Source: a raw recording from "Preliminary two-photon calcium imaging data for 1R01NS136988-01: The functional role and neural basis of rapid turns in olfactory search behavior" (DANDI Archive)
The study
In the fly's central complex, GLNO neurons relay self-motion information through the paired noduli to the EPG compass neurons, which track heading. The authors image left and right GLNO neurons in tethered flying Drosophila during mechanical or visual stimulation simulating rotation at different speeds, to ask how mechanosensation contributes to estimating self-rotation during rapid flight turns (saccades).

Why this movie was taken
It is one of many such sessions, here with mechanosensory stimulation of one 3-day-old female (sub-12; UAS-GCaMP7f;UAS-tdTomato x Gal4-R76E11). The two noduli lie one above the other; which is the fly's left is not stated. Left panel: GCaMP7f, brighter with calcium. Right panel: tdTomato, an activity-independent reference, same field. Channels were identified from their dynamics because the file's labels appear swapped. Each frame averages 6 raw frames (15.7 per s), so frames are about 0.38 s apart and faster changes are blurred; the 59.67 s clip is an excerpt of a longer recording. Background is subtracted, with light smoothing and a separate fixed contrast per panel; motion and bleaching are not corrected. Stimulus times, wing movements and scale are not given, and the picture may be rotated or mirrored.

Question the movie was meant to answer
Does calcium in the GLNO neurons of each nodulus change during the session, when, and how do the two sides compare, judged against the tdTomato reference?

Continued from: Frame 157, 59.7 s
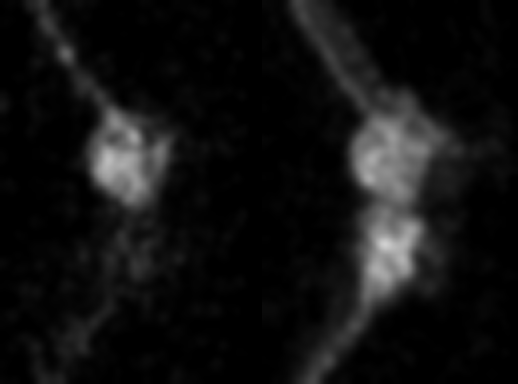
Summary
GLNO neurons bring self-motion signals into the paired noduli, where in other work they provide input to PEN neurons (PMC9477501). PEN activity in the noduli follows turning and shifts the EPG heading signal (PMC5440168). A left-right difference in GLNO activity could therefore report turn direction, and its size perhaps turn strength.

Over the minute, the two terminal arbors mostly alternate. The upper side leads at 0 s, the lower takes over by 1.9 s, and repeated lower bursts follow, including near 4, 11, 15, 18.5, 21 and 23 s. The upper side leads again near 9, 16.4, 27, 31, 35 and 45 s, and from 58.5 s to the end; some of these leads last under a second. Lower-side phases often last longer, notably about 21-25, 36-41 and 46.7-53.9 s, the last broken by a near-balance at 50.9 s. Several wane and refill in pulses, which argues against simple adaptation. Swings are graded, and both arbors are low and nearly equal around 7.6 and 32.5-34.8 s. A shared input of changing sign, with drive to one side and withdrawal or inhibition of the other, probably explains this.

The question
The movie answers the question partly. Calcium clearly changes in the GLNO terminals of both noduli, usually in opposite directions (correlation about -0.7). At 0.0, 44.8 and 59.7 s the upper arbor leads; at 11.1 s the lower is filled and the upper nearly silent; at 27.9 s both are partly active during a handover. tdTomato persists in both arbors, so loss of tissue from focus cannot explain the reversals. In each arbor tdTomato follows GCaMP7f weakly, as expected if some GCaMP7f light leaks into the reference; such leak cannot create the GCaMP7f swings. Real focus loss exaggerates lower falls at some reversals (26.4, 35.2 s). Lower peaks look brighter, but relative to tdTomato the two sides reach similar peaks and similar floors, so the apparent size difference is largely labelling. Without stimulus or wing records the cause remains unassigned.

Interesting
1. The suppressed arbor sinks below its level during balance (lower side at 31.4 versus 32-34 s). Resting GLNO cells may be tonically active, letting each side signal both turn directions. I am moderately confident. Test: ratio traces aligned to graded rotations in both directions, with inhibitory inputs silenced.

2. The lower side leads for longer: more than half of the minute, against about a quarter for the upper, even relative to tdTomato. Similar peaks on both sides make a large difference in response gain less likely than a biased stimulus or a fly attempting turns mainly one way. The bias is clear here; its cause is not. Test: mirrored stimuli and wing-stroke recording across several flies.

3. Neurite calcium follows arbor calcium by about one frame (0.4 s) on both sides. It outlasts the arbor (lower side at 54.3 s) and builds later (upper side at 59.7 s), and the lag remains after dividing by neurite tdTomato. Calcium may rise and clear more slowly there, or spikes and local terminal input may be partly separate. I am moderately confident of the lag, not of its cause. Test: fast volumetric imaging with voltage and calcium sensors in neurite and terminals.

